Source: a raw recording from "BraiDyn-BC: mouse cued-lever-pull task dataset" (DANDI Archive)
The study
An open collection pairing wide-field calcium imaging of the mouse dorsal cortex with behavioural measurements over 15 sessions of learning to pull a lever for water after a tone. The same mice were also imaged at rest and, after training, under anaesthesia during sensory stimulation. It was made to relate cortex-wide activity to movement and learning.

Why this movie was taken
It is one of many resting recordings, before the first training day; nobody chose it for its content. Head-fixed awake female VGluT1-Cre::Ai162 mouse, 192 days old, GCaMP6s in excitatory neurons, imaged through the intact skull; population signal, not single cells. No tones or rewards; lever free to pull. Olfactory bulbs top, visual cortex bottom, left hemisphere left. Left panel: blue-excited fluorescence, fixed contrast. Right panel: blue minus violet dF/F against each pixel's 25th percentile, -7.0% (black) to +43.9% (white); some blood-flow signal remains on vessels. 199 frames, 0 to 59.4 s, about 0.3 s each (9 raw frames averaged), so faster changes are blurred. Scale not recorded. Lever-pull bouts include 1.2, 5.7-5.9, 10.1-11.4, 13.6-13.8, 16.3-16.7, 25.6-27.0, 28.1-29.2, 37.3-38.4, 42.2-43.1 and 55.0-59.4 s; licks accompany some. Load-sensor movement is highest at 6-8, 26-28 and 56-59.4 s.

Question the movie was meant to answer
How does activity across the dorsal cortex vary over time in an untrained resting mouse, and does it relate to spontaneous movements?

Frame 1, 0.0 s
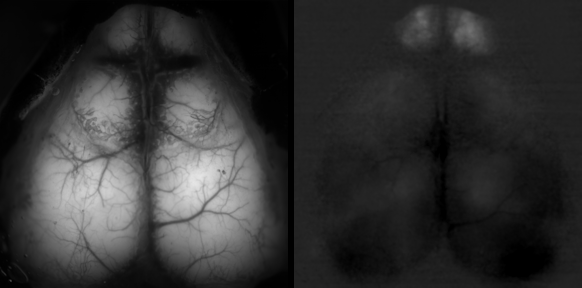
The dorsal cortex of an awake mouse lies under intact skull, with excitatory neurons carrying GCaMP6s. When these cells fire, calcium enters and the indicator brightens, so each patch pools the spiking and synaptic drive of many somata, dendrites and axons, smoothed by the sensor's slow decay. The olfactory bulbs sit in front, then frontal and motor cortex, somatosensory cortex laterally and visual cortex behind. Callosal axons and shared thalamic and neuromodulatory input normally keep the two hemispheres in step. The recording asks how this activity drifts in an untrained animal, and whether movements the mouse chooses to make recruit it.

At the start the neocortex is quiet: most areas sit near or below their own low baseline, and posterolateral visual cortex on both sides is lowest, with a faintly higher patch in medial parietal cortex, clearer on the right. The olfactory bulbs are the exception, both clearly raised, probably because breathing and odour input drive their VGluT1-expressing mitral and tufted cells independently of cortical state. The dark midline sinus and draining vein most likely carry leftover blood signal rather than neuronal silence. The first lever pull comes only at 1.2 s, so this is a pre-movement reference.

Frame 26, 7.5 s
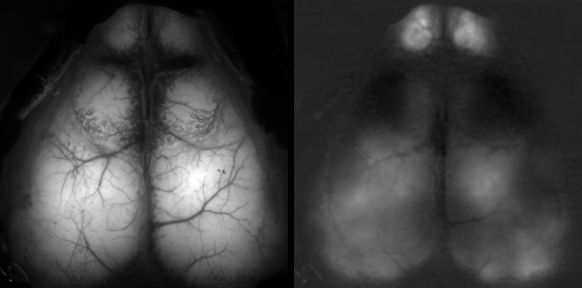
The cortex moves between two patterns of activity. With the 1.2 s pull, frontal and motor areas of both hemispheres light up together with lateral sensory cortex, stronger on the right, while the olfactory bulbs, already falling before the pull, lie below baseline. By 2.4 s sensorimotor cortex has dropped well below baseline, so the burst was brief; recurrent inhibition or loss of shared drive could end it, though delayed blood inflow may deepen the dip. A second frontal burst starts at 3.6 s and peaks at 3.9 s near 35%, against about 25% before, reaching lateral sensory cortex and then giving way to a deep trough at 4.8-5.4 s. No pull or lick is recorded there and body movement is low, so such bursts may also arise from internal drive.

From the 5.7-5.9 s pull, with licks, as body movement rises, activity settles further back, in medial somatosensory-parietal cortex, probably limb and trunk areas, and in visual cortex, peaking at 6.6 s. It lasts, weaker, to 7.5 s while anterolateral frontal cortex falls below baseline. Limb and trunk feedback plus arousal, which raises visual responses in other mice, would fit. The bulbs now rise too, perhaps through sniffing; their earlier fall as frontal cortex rose supports partly separate drive.

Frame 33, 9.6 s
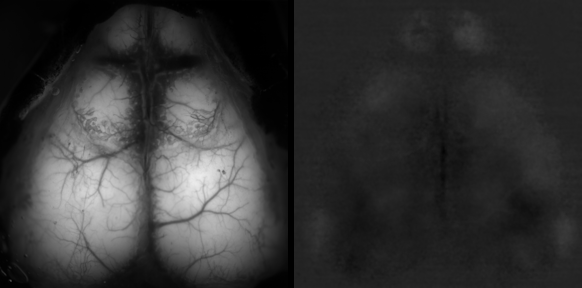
The movement-linked state ends here, and activity shifts between areas before it collapses. From 7.5 to 8.1 s the medial somatosensory-parietal and visual signal fades while the frontal dip fills in. By 8.4 s lateral somatosensory cortex, probably the whisker or face area, stands out on both sides, with weak frontal activity and lingering visual signal. Whisking or facial movement following the limb and trunk movement could explain the shift, but no whisker record is given here.

Between 8.4 and 9.0 s nearly all cortex falls to or below baseline, reaching its lowest at 9.3 s. GCaMP6s itself decays over hundreds of milliseconds, so excitatory firing probably dropped sharply and broadly. The bulbs, bright until 8.4 s, fall with it; waning arousal and sniffing after the 6-8 s movement would fit, and delayed blood flow may deepen the trough. The faint anterolateral rise at 9.6 s precedes the 10.1 s pull but is too weak to call preparatory.

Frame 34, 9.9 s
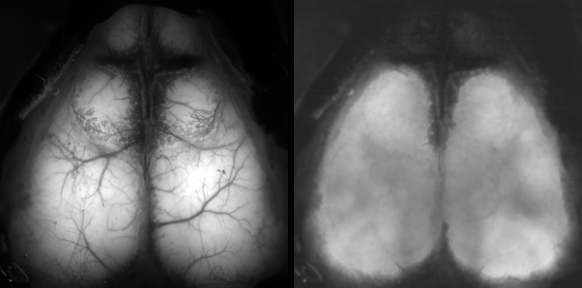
Nearly the whole neocortex of both hemispheres becomes active within one averaged frame, so excitatory populations probably fired almost together. From the trough, the signal jumps to roughly 20-35% above baseline, strongest in visual and frontal cortex and along the lateral sensory edge, and weaker in medial parietal-retrosplenial cortex and a right posterolateral patch that was already low. Any spread from a starting area is too fast to resolve here. The olfactory bulbs stay near baseline, which argues against a general flash of light and supports their separate drive.

The recorded pull starts at 10.1 s, so a shared arousal or motor drive could be recruiting cortex around its onset, but averaging blurs which came first. A hypersynchronous, interictal-like discharge is another possibility. Such events occur in some GCaMP6 transgenic lines, though they were rare or absent in the VGluT1-Cre crosses tested and typically spare visual cortex [PMC5604087], which responds strongly here. Blue-excited fluorescence itself rises by about 25% across cortex, matching the corrected signal, so the violet correction did not create the jump.

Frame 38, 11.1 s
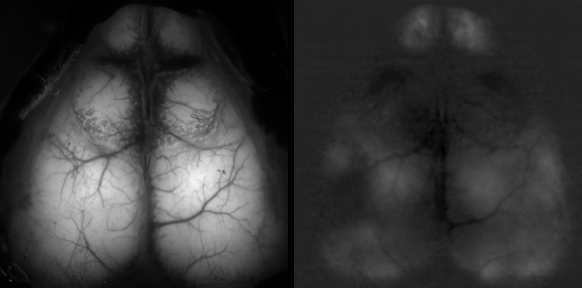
The cortex-wide surge breaks up region by region while the lever pull continues, so the lever movement alone does not hold it up. Frontal cortex falls first at 10.2 s while visual cortex stays high. By 10.5 s visual cortex has dropped too, leaving paired medial somatosensory patches, probably hindlimb and trunk, and lateral sensory spots, probably whisker or face. These persist at 10.8 s and are faint by 11.1 s, when frontal cortex is slightly below baseline. Sensory feedback could sustain these patches after the shared drive ends, as after the earlier pull. The roughly one-second fall partly reflects slow GCaMP6s decay, so the burst of firing was probably shorter.

The olfactory bulbs brighten slightly throughout, again opposite to neocortex, perhaps through sniffing.

The midline sinus stands out at 10.2-10.5 s, as the mouse licks, then darkens with its joining veins. Neurovascular responses usually take longer, so movement-driven venous pressure is likelier. The flash follows the neocortical peak, so it does not account for the surge.

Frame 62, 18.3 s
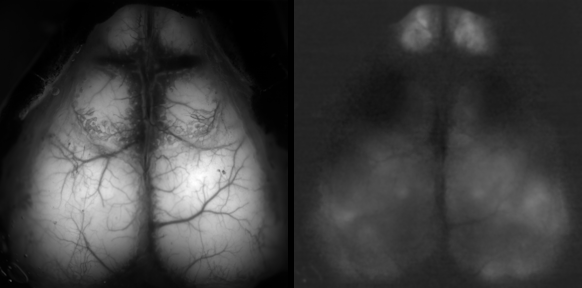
The cortex stays in a shallow post-surge trough to about 13 s, then takes on two opposite patterns around two pulls, so a pull does not have one fixed cortical signature. Around the 13.6 s pull, anterolateral frontal cortex becomes strongly active on both sides while visual cortex lies at or below baseline. This region probably includes tongue-jaw or forelimb motor cortex; no lick contact is recorded, so forelimb drive or jaw movement without contact fits better than licking. By 14.7 s only weak lateral sensory patches, perhaps whisker or face areas, stand out, and at 15.9 s the neocortex is quiet and the bulbs are deeply low.

During the 16.3-16.7 s pull, which begins with a lick, most sensory cortex and the bulbs rise together, with medial somatosensory cortex reaching about 20-25% on the right. Somatosensory-parietal and visual cortex remain raised at 17.1 s, weaken but persist at 18.3 s, outlasting the pull by over a second, while anterolateral frontal cortex sinks to or below baseline. Posture, limb feedback or arousal could sustain this, as at 7.5 s. The bulbs rise with posterior cortex, so they are not simply opposite to neocortex.

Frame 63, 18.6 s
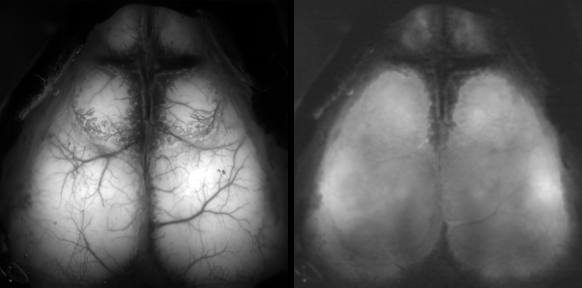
Excitatory populations across both hemispheres of the neocortex become active again within one averaged frame, a second near-synchronous surge like the one at 9.9 s. A new short pull is recorded at 18.6-18.9 s, so this surge too falls at a pull onset. That strengthens the link suggested at 9.9 s, but the averaging cannot show whether a shared motor or arousal drive launched both, or whether a burst of cortical firing produced the movement.

The balance between areas differs this time. Lateral sensory cortex, probably whisker or face area, peaks near 35%, slightly more on the right. Frontal cortex swings from around or below baseline to about 28%, while visual and retrosplenial cortex rise least. Shared thalamic, callosal or arousal drive could recruit these areas together, and an interictal-like discharge also remains possible.

The bulbs fall by about a third as neocortex rises. Blue-excited fluorescence climbs as much as the corrected signal, supporting calcium entry. Tissue outside the brain brightens too, but weakly, as light scattered from glowing cortex would.

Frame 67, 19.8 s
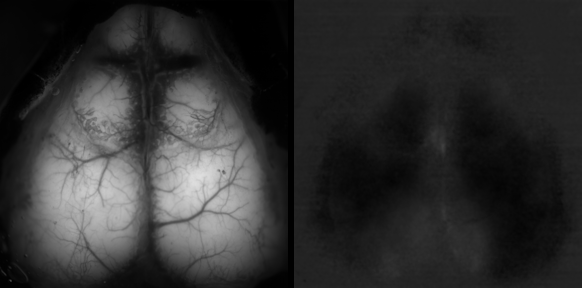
The second surge collapses within about a second, and sensorimotor cortex swings into a trough. The neocortex is still well raised at 18.9 s, as the short pull ends, but by 19.2 s only lateral sensory patches and a left somatosensory patch, perhaps forelimb, stand out weakly. Medial frontal and somatosensory cortex drop below baseline at 19.5 s, and lateral sensory areas follow at 19.8 s. Medial visual-retrosplenial cortex, among the least recruited areas, stays near baseline, so suppression may partly scale with preceding activity, through recurrent inhibition, after-hyperpolarisation or delayed blood inflow. Frontal cortex fits this less neatly.

No paired medial somatosensory patches persist as after 9.9 s. That pull went on for over a second while this one lasted about 0.3 s, consistent with limb feedback having sustained them. The steepest drop, 18.9-19.2 s, is fast for GCaMP6s decay, yet blue-excited fluorescence falls just as far, so the violet correction did not produce it; blood inflow could still speed it.

The bulbs hold near 10% as neocortex falls, then drop to or below baseline at 19.8 s, so their activity is offset in time, not simply opposite.

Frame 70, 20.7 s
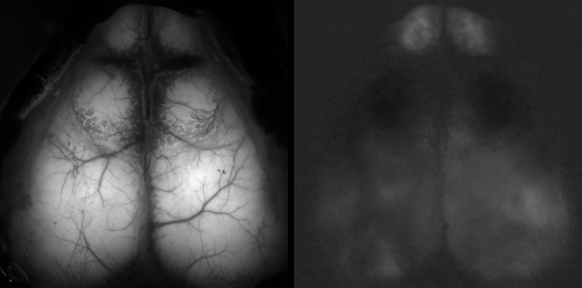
Sensory and visual cortex recover from the trough within about 0.6 s and enter the posterior-weighted state seen at 7.5 and 17.1 s, while medial frontal cortex stays slightly suppressed. Medial somatosensory-parietal cortex fills in first, at 20.1 s, while lateral sensory areas are still low. By 20.4 s the right hemisphere is broadly raised, and by 20.7 s a right posterolateral patch, perhaps whisker or barrel cortex, reaches roughly 10-15% above baseline. The left shows weaker spots and a medial visual patch. Anterolateral frontal cortex hovers near baseline.

No pull or lick is recorded here, so this state does not need one. Left whisker or body input could favour the right side, though uneven blood-signal correction could too. The bulbs climb from below baseline at 20.1 s to about 10% by 20.7 s, rising with posterior cortex, so sniffing with arousal is plausible.

The midline sinus hardly changes while cortex brightens around it, so the recovery is unlikely to be mainly vascular.

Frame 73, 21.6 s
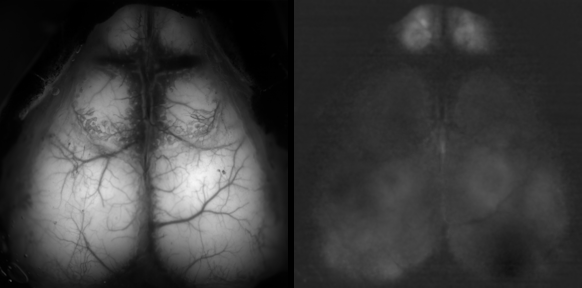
Excitatory populations across both hemispheres produce a third cortex-wide surge at 21.0 s, only 2.4 s after the second and again with a recorded pull, a single brief deflection at 21.0 s. It starts from the posterior-weighted state, so a preceding trough is not required. Slightly suppressed frontal cortex jumps to about 35%, and right lateral sensory cortex, perhaps whisker area and already weakly active, reaches about 40%. Left posterior visual cortex is also strong, while its right counterpart lags. Brief shared drive could recruit these areas and the pull together; equally, an interictal-like discharge could jerk the lever.

The surge falls by about 40% at 21.3 s and is nearly gone by 21.6 s, leaving weak medial somatosensory and visual activity, while right posterolateral visual cortex drops below baseline. Blue-excited fluorescence brightens as much as the corrected signal at the peak and falls with it, supporting a real calcium component. The collapse is fast for GCaMP6s, so blood inflow may add to it.

The bulbs rise with the surge and stay near 15%, so a surge need not come with a bulb decrease.

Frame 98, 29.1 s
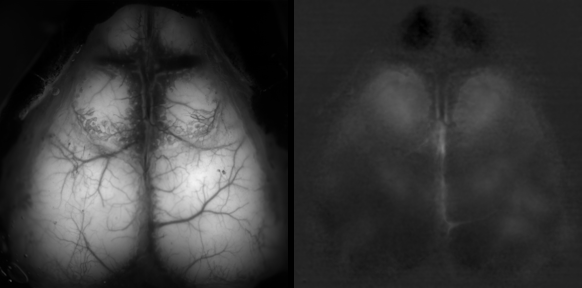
The cortex hands activity from frontal to somatosensory areas as a pull turns into whole-body movement. After a trough centred on 21.9-22.2 s, lateral sensory and visual areas are weakly raised by 25.2 s, with the bulbs up, just before the 25.6 s pull; arousal or preparatory movement could explain this. At 25.5-25.8 s anterolateral frontal cortex rises strongly on both sides, to about 25-29%, as the pull starts and licks begin, fitting forelimb and tongue-jaw motor drive.

As body movement nears its peak, frontal activity fades. Paired medial somatosensory patches, probably hindlimb and trunk, lead by 26.4 s and reach about 24-32% at 27.3 s, with weaker anterolateral extensions, perhaps forelimb. Blue-excited fluorescence brightens there too, supporting real calcium entry. They remain raised at 27.9 s, between pulls. Limb and trunk feedback plus motor drive would fit this sustained response.

With the 28.1 s pull, medial frontal and lateral sensory spots, stronger on the left, rise briefly, and by 29.1 s activity has shifted to modestly raised frontal cortex, while posterior cortex and bulbs lie at or below baseline. The midline sinus, brightest during the 25.8-26.1 s licking, probably reflects movement-linked venous pressure.

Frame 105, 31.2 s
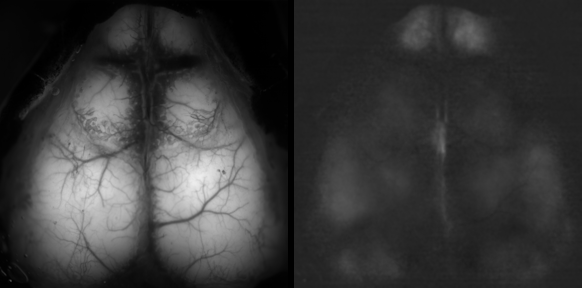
Activity returns to sensory cortex after the pull ends at 29.2 s, and different areas rise and fall separately. Frontal activity fades by 29.4 s. At 29.7 s lateral sensory cortex sinks below baseline while paired medial somatosensory patches, probably hindlimb and trunk, stay weakly raised, more on the right. Limb feedback from letting go of the lever or resettling posture could spare them, although no pull is recorded here.

At 30.0 s anterolateral frontal and lateral sensory cortex, perhaps whisker or face area, rise on both sides while posterolateral cortex is still low. They peak at 30.3 s, near 10-13%, together with the right medial somatosensory patch. By 30.6 s visual cortex has joined weakly. Frontal cortex then fades first, leaving weak lateral sensory and visual activity at 31.2 s. This slow, modest wave is much weaker than the surges.

The bulbs are lowest at 30.0 s and climb to about 10% by 31.2 s, after the neocortical rise. Whisking with sniffing as arousal returns could link them. The midline sinus stays bright and dims only slightly, fitting a lingering blood-volume change after movement.

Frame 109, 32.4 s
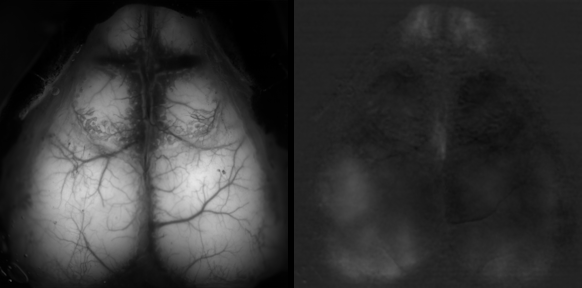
Excitatory populations fire in a fourth cortex-wide surge at 31.5 s, weighted toward frontal cortex and locally the strongest yet. Both frontal lobes jump from near baseline to the display limit, about 44% or more, with lateral sensory areas next, while posterior visual cortex is largely spared. A pull is recorded at 31.4-31.9 s, so this surge again falls at a pull onset; shared motor drive would fit its frontal weighting, although an interictal-like discharge that moved the limb remains possible. Blue-excited fluorescence in frontal cortex rises by about 50%, supporting calcium entry. The weak brightening outside the brain fits scattered light.

The surge weakens by 31.8 s and is faint by 32.1 s, although the pull lasts to 31.9 s. It leaves frontal cortex below baseline at 32.4 s. Visual cortex, the least recruited, stays modestly raised, especially on the left. This supports suppression scaling partly with preceding activity, but part of left lateral sensory cortex, perhaps whisker area, also stays raised despite strong recruitment.

The bulbs dip at 31.5 s, partly recover by 32.1 s, then fade, repeating the dip seen at 18.6 s but absent at 21.0 s.

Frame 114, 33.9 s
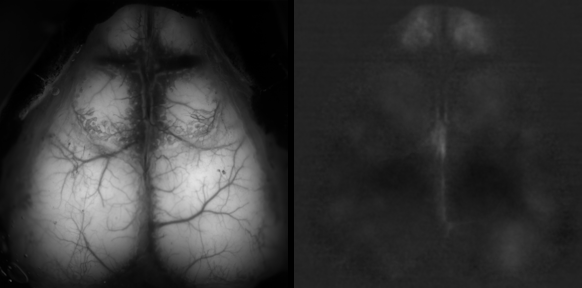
The fourth surge gives way to a deep, front-weighted suppression, followed by recovery from back to front. By 32.7 s frontal cortex on both sides has sunk close to the display floor, about 7% below baseline, with sensorimotor cortex also well below baseline. The left lateral sensory patch, perhaps whisker cortex, fades by 33.0 s, while weakly raised left visual cortex is largely spared. The surge thus leaves its longest trough in the frontal areas it recruited most, supporting activity-dependent suppression through inhibition or after-hyperpolarisation. Delayed blood inflow also fits the timing, and the draining vein losing its dark contrast shows a residual vascular signal.

A brief pull is recorded at 33.0 s, inside this trough, yet no area rises strongly with it. A pull can therefore occur without a surge, perhaps because cortex is refractory or because the movement is small. Lateral sensory areas recover weakly by 33.3 s, but frontal cortex stays low until 33.6 s, then edges above baseline at 33.9 s as medial somatosensory-parietal cortex dips.

The bulbs fall below baseline at 32.7-33.0 s and rebound by 33.3 s, just after the pull and before frontal cortex, perhaps with renewed sniffing.

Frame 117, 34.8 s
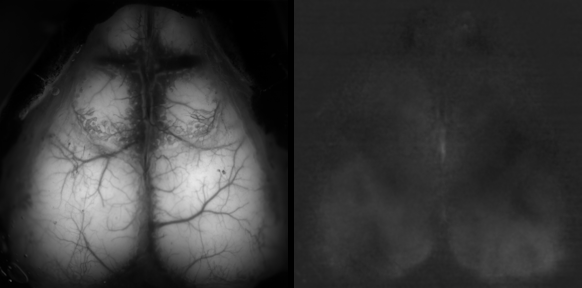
Excitatory populations across both hemispheres enter a fifth cortex-wide surge at 34.2 s, 2.7 s after the fourth and, unlike the last four, with no pull or lick recorded near it and little body movement. From near baseline, most of the neocortex reaches roughly 20-30%, with frontal cortex, left lateral sensory cortex and right posterolateral visual cortex highest. The visual patch was already weakly raised at 33.9 s, so local excitability may bias how strongly an area is recruited. Visual cortex was largely spared at 31.5 s, so the surges have no fixed focus. This one shows that a surge does not require a recorded pull; brief internal drive, an undetected movement or an interictal-like discharge all remain plausible.

Blue-excited fluorescence rises as much as the corrected signal, supporting calcium entry. The signal halves by 34.5 s and nearly vanishes by 34.8 s in both, fast for GCaMP6s, so blood inflow may speed the fall.

Weak visual activity outlasts the surge, and no deep frontal trough has followed yet. The bulbs barely change during the surge, then slip to or below baseline.

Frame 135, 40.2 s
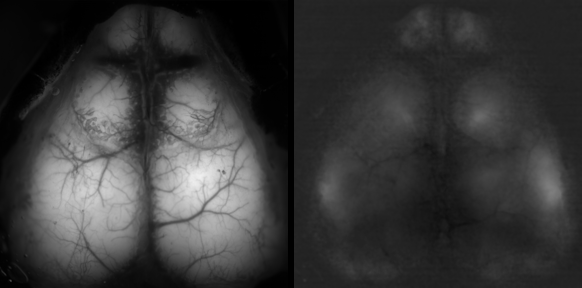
The fifth surge is followed by a broad trough: from 35.1 s nearly all neocortex is below baseline, deepest at 35.4-35.7 s, while the bulbs rise. Frontal and lateral sensory cortex recover weakly by 36.6 s, before the 37.3-38.4 s pull.

Activity then moves from front to back through the pull. Frontal and anterolateral sensory cortex lead at 37.5-37.8 s, during licking, so tongue-jaw as well as forelimb drive could contribute; the flashing midline sinus suggests movement also changes venous pressure. By 38.4 s the whole neocortex is raised, with peaks in medial somatosensory cortex, probably hindlimb and trunk, and left visual cortex; blue-excited fluorescence brightens over the right medial patch, supporting calcium entry. These somatosensory and visual areas outlast the pull at 39.3 s as frontal cortex falls, again fitting limb feedback plus arousal.

At 40.2 s paired medial frontal spots and lateral sensory patches, stronger on the right, replace them. Whisker motor and barrel cortex are reciprocally connected in mice, so whisking could co-activate them, but no whisker record is given here. The next pull starts at 40.4 s, so this pattern may belong to its onset.

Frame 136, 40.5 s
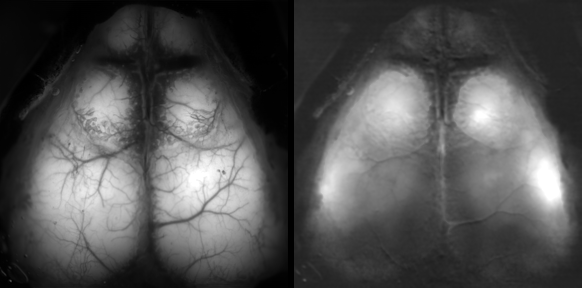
Excitatory populations enter a sixth surge, and this one amplifies a pattern that was already present. The medial frontal spots and lateral sensory patches, about 10-20% above baseline at 40.2 s, stay in place while the right-sided ones climb to or near the display limit, about 44%. Activity also fills both frontal lobes to roughly 30-35%, whereas medial parietal cortex rises modestly and posterior visual cortex hardly at all. This supports local excitability biasing recruitment, as at 34.2 s.

A pull is recorded at 40.4-40.9 s with a lick at 40.6 s, so the surge accompanies a movement, and the pattern at 40.2 s may be its first sign. Forelimb and facial drive would fit the frontal activity. A strong whisk engaging the proposed whisker motor-barrel loop would fit the paired sites and shared right-sided bias better than the lever itself, but interictal-like discharge recruiting primed areas remains possible.

The bulbs stay near 5%, so they do not dip this time. Blue-excited fluorescence rises with the corrected signal. The midline sinus and its joining vein brighten, so movement-linked blood signal may add a little, but would not readily select these sites.

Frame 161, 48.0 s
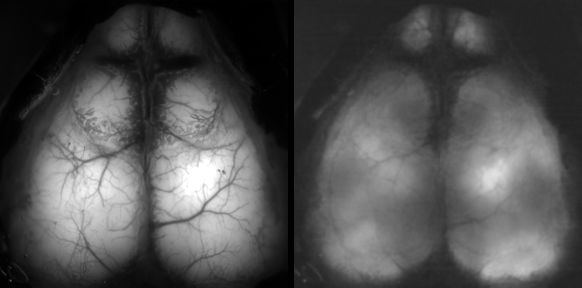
The sixth surge leaves frontal cortex near the display floor at 41.7 s and sensorimotor cortex below baseline, while barely recruited visual cortex is raised, again consistent with activity-dependent suppression. Around the 42.2-43.1 s pull, medial somatosensory-parietal cortex joins visual cortex as anterolateral frontal cortex stays low. By 44.1-44.4 s this reverses: frontal cortex is weakly raised and the medial somatosensory sites dip, perhaps through loss of limb feedback or local suppression. At 45.6 s the neocortex is quiet.

The bulbs, left visual cortex and right medial somatosensory cortex rise weakly at 46.8 s. Most neocortex then climbs over about a second, through licks at 47.2-47.6 s and a brief pull at 47.6 s, so this is a build-up and not an abrupt surge. By 48.0 s the right medial somatosensory patch is near 35%, with right visual cortex also strong and medial frontal cortex less so. The midline sinus flashes at 47.4 s with the licking but has dimmed again by 48.0 s, and blue-excited fluorescence is brighter over the patch, supporting real calcium entry. The rise begins before the first lick, so arousal or preparation with sniffing probably starts it and limb or trunk feedback adds to it.

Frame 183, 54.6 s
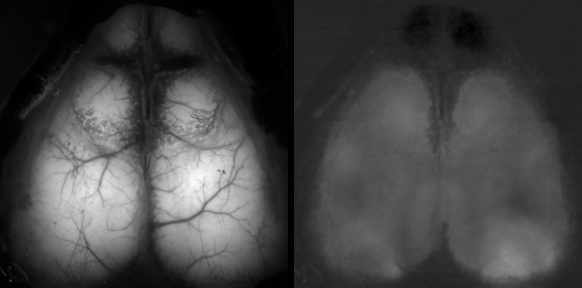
The cortex passes from a fading posterior state through a brief frontal burst and quiet, shifting patterns to broad activity just before the 55.0 s pull. Medial somatosensory cortex, probably hindlimb and trunk, peaks at 48.3 s, near 38% on the right, and with visual cortex is still raised at 49.2 s while frontal cortex is near baseline. These areas thus outlast any surge, so limb or trunk feedback with arousal fits. By 50.1 s most neocortex is only weakly raised.

At 51.0 s both frontal lobes rise to about 15-20%, with weaker activity elsewhere, and fall again by 51.3 s. No pull or lick is recorded and body movement is low, so internal drive is plausible. A sensorimotor trough follows at 51.9 s. By 52.5 s left lateral sensory cortex, perhaps whisker area, right posterolateral cortex and the bulbs are raised. At 53.4 s visual cortex stays weakly raised while medial somatosensory-parietal cortex and the bulbs fall below baseline, so posterior activity and the bulbs are not firmly coupled.

Right visual cortex builds to 12-14% at 54.0-54.3 s. By 54.6 s nearly all neocortex is raised roughly 10-20%, highest in right visual and frontal cortex. Preparation or arousal before the pull could explain this, but a surge's edge is possible. Bulbs below baseline argue against a general optical artefact.

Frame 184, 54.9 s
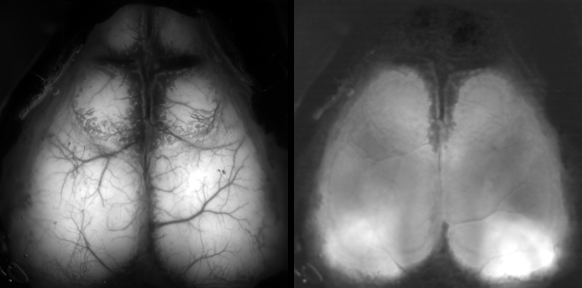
Excitatory populations across both hemispheres enter a seventh cortex-wide surge, the first dominated by visual cortex. The broad rise at 54.6 s was therefore probably its leading edge. Right visual cortex, already the highest area, reaches the display limit (about 44% or more), and left visual cortex, only weakly raised before, climbs to about 40%. Callosal or shared thalamic drive could match the two sides, with local excitability again favouring a primed area. Frontal cortex reaches roughly 25%, while lateral sensory cortex rises least, so the surges have no fixed focus.

The pull starts at 55.0 s, and this averaged frame may overlap it, but the rise at 54.6 s came first. Pull feedback therefore cannot have started it; pre-movement arousal or drive could, as could interictal-like discharge.

The bulbs rise slightly from the display floor, so they do not dip with every surge. Blue-excited fluorescence brightens posteriorly, supporting calcium entry, although newly visible vessel edges suggest some displacement or blood signal.

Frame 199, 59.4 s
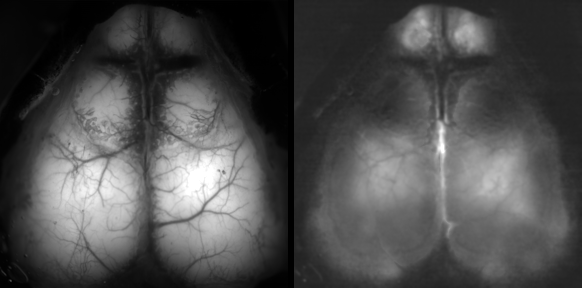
Somatosensory cortex holds a sustained response through the long pull, after the visual peak of the seventh surge collapses within 0.9 s. By 55.8 s visual cortex has lost most of its signal, while medial and anterolateral somatosensory areas stay raised. As body movement becomes strong, paired medial patches, probably hindlimb and trunk, sharpen and reach about 35-38% on the right at 57.0-57.9 s. They persist to the end, slightly weaker, at about 23% on the left and 30% on the right. Limb and trunk feedback plus motor drive fit this best. The midline sinus is bright around the 55.3-55.7 s licks, dims at 57.0 s and brightens again while the patches persist, so vascular signal alone cannot explain them.

Anterolateral frontal cortex falls to about baseline by 57.0 s, whereas strongly recruited visual cortex is modestly raised. This weakens my idea that suppression scales with surge strength; movement state may matter more.

The bulbs rise by 56.4 s, dip at 58.8 s and recover, perhaps with sniffing. Sustained somatosensory activity thus tracks body movement, while brief surges tend to fall at pull onsets, though the one at 34.2 s had none.

